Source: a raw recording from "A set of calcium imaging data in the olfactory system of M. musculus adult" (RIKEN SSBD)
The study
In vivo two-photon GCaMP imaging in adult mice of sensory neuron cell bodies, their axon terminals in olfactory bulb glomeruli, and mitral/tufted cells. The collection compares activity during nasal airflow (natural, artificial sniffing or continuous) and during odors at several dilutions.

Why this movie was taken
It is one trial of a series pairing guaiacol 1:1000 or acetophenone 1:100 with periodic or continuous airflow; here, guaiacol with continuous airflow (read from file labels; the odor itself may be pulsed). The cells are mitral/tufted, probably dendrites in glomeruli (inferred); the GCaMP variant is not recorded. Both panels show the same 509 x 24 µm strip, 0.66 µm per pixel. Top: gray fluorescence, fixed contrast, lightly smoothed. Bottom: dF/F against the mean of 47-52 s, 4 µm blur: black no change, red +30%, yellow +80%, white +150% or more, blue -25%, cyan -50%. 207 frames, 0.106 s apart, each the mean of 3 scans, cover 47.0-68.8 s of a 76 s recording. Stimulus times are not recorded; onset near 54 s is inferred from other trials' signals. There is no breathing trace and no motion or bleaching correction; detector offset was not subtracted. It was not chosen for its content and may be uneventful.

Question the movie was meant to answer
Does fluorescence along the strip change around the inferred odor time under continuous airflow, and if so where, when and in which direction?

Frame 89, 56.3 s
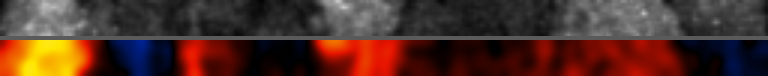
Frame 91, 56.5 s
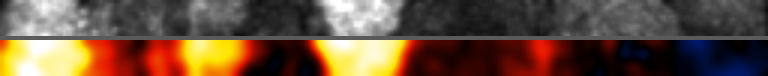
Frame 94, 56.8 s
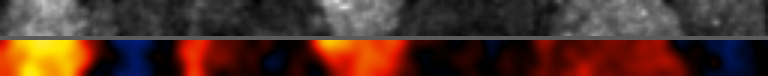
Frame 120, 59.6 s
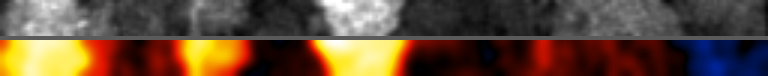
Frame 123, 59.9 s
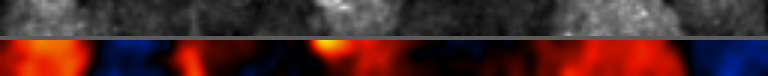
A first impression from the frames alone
A patch between two excited glomeruli is excited for the first bouts, then falls below baseline between bouts. Frames: this tissue rises about 30% at 54.6 s. By 55.0 s part of it is below its mean, although the left-end patch beside it is still strongly raised. It is below its mean in most sampled troughs (55.7, 56.3, 56.8, 58.1, 59.4, 59.9, 60.4 s), and its peak rises shrink until almost none is left at 60.1 s. The notes treated its rise as weak drive or blurred light. Light from the left end should keep it positive in troughs, so a negative sign needs a process of its own. Inference: a weakly driven glomerulus that receives growing inhibition, or whose sensory drive is suppressed by guaiacol, so that net excitation is lost over successive pulses. Such a sign change within one response, between two excited neighbours, would show local contrast sharpening.

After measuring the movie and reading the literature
Weakly driven glomerulus dips between odor pulses
In three guaiacol trials from one strip of mouse olfactory bulb, a glomerulus that acetophenone strongly excites gave only small rises to guaiacol pulses and dipped below its pre-odor brightness in all 27 gaps between pulses, although its average over the odor fell in only two of the three trials.

What could not be tested comes first: there is no imaging of sensory input, no breathing trace and no second animal, so the cause of the dimming is open. The main movie also speaks against net suppression. Averaged over the odor from the third bout, the patch core is +0.2%, not below its pre-odor range; net loss appears in two of three guaiacol trials (-4.6 and -9.8%).

What is seen is narrower and repeatable. The dim patch is a separate glomerulus: acetophenone drives it at every pulse while both neighbors rise once and sink below baseline. Under guaiacol, its left core gives small peaks that fall from 22% to about zero in the main movie. Between pulses it lies below its pre-odor mean in 27 of 27 gaps over three trials, and below the pre-odor 5th percentile in 23 of 27. Troughs were timed on the right neighbor, so noise in the patch did not choose them. At those times in the main movie the left neighbor is +70%. The gray panel, free of the dF/F blur, agrees in three of three trials, and a dim reference region is never below baseline, so blur and bleaching do not explain it. Sideways shift is negligible; axial shift is not excluded. The right stripe of the patch is different: in the main movie it stays net positive and its troughs are within the pre-odor range.

The trace resembles a scaled copy of the right neighbor plus a negative level of 11-17%. The reader's refuting pattern is thus met in shape, but an offset present all along would not lower the troughs at odor. The fitted level is an extrapolation: an edge zone that is net excited also gives a negative intercept. Build-up is not established. The level deepens slightly in two trials and not in the third, and pulse size falls in all three, partly with adapting neighbors.

Contrast sharpening is weakly supported at best. The one other compartment between excited neighbors passes the 5th-percentile test in 0 of 27 gaps, though it is dim; one at the far right is below zero in 27 of 27. In the single periodic-airflow trial, airflow-locked maxima fall from +12 to -2.5% and minima from -13 to -18%, with rebound afterwards; in the two continuous trials the patch stays low after odor instead. Reduced drive and inhibition both fit.

The nearest paper opened, PMC8059884, already reports suppressive and biphasic mitral/tufted glomeruli, with suppression mostly matched by reduced glutamate and no general surround. Only this instance is left as new. The source paper was not available.

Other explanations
1. Growing lateral inhibition between two excited neighbors, i.e. local contrast sharpening (first reader). About 0.12. For: the fitted level deepens slightly from early to late in 2 of 3 trials (-10.3 to -12.9, -11.6 to -13.7) but not in the third (-17.4 to -15.9); it also deepens from bout 1 to bout 2 in 21 and 22 (-5.5 to -10.6, -6.7 to -14.4); pulse size falls in all three (18 to 12, 17.5 to 8, 15 to 12%). Against: the one other compartment tested between two excited ones (x 262-300) is below the 5th percentile in 0 of 27 gaps, though it is dim and may have little signal to lose; one at the far right (x 700-750) is below zero in 27 of 27 and suppressed on average in 3 of 3 trials.
2. Reduced sensory drive (guaiacol lowers tonic or airflow-driven input). About 0.40 as the cause. For: lost airflow-locked maxima in 1 periodic trial; PMC8059884 finds suppressed calcium usually has suppressed glutamate. Untested here.
3. Broad feedforward, interglomerular or granule-cell inhibition. About 0.35 as the cause. For: several compartments go below baseline after odor (left -20%, x 330-390 -29%). Untested here. (2 and 3 are causes within the best explanation and may both act.)
4. Light from neighbors makes the positive pulses. About 0.5 for Pa, 0.2 for Pb. For: Pa is the minimum of the peak profile (4%) and follows R. Against: Pb is a local maximum (18%). It cannot make negative values.
5. Drift, motion or focus: about 0.05. Axial shift is not excluded, but the dim reference is never below baseline (0 of 27).
6. Spontaneous fluctuation: about 0.05. Single pre-odor frames reach -8.3% and 4 of 27 troughs are within the 5th percentile; the trial averages are not.
7. Main movie only: an ordinary weak excitation whose fast decay dips below baseline, with no net suppression. About 0.2; the other two trials argue against it.

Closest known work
NEAREST: PMC8059884 (opened in passages), glutamate and calcium imaging of mitral/tufted tufts. Same: excitatory, suppressive and biphasic responses within one odor presentation (glutamate: 7.2% suppressed, 3.5% biphasic of 748 glomerulus-odor pairs); suppressed calcium nearly always with suppressed glutamate; no widespread surround inhibition. Differs: inhalation-driven, not odor pulses in steady airflow. Left as new here: only this instance, one glomerulus strongly excited by acetophenone and showing below-baseline troughs under guaiacol in steady and periodic airflow.
PMC6597857 (opened in passages): inhalation-linked suppression in mitral and tufted cells, rare by its criterion; detection depends on baseline activity. Differs: single cells, single inhalations.
PMC11908152 (opened in passages): suppressed and non-monotonic mitral/tufted glomeruli in awake mice. Differs: concentration series.
PMC6367436 (abstract only): strong lateral inhibition scarce, from unorganized surrounding glomeruli.
PMC5719977 (abstract only): mitral cells adapt to continuous odor.

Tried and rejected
Came out against my reading: net mean in movie 21 is not below its null; the fit intercept is also negative in the net-excited edge zone, so it is not proof of suppression; Pb in movie 21 does not change sign; fits including baseline frames leave late residuals of -3.6 and -5.6% in 21 and 22, compatible with some build-up; post-odor sign differs between trials. The two-neighbor fit gave a negative left weight in Pa, not physical as light bleed, so R alone was used. I withdraw my earlier statement that build-up is excluded. I also withdraw that periodic-trial troughs are hardly changed: cycle minima do fall, by about 5 points. Bleaching, lateral motion, repeated frames and blur rejected.

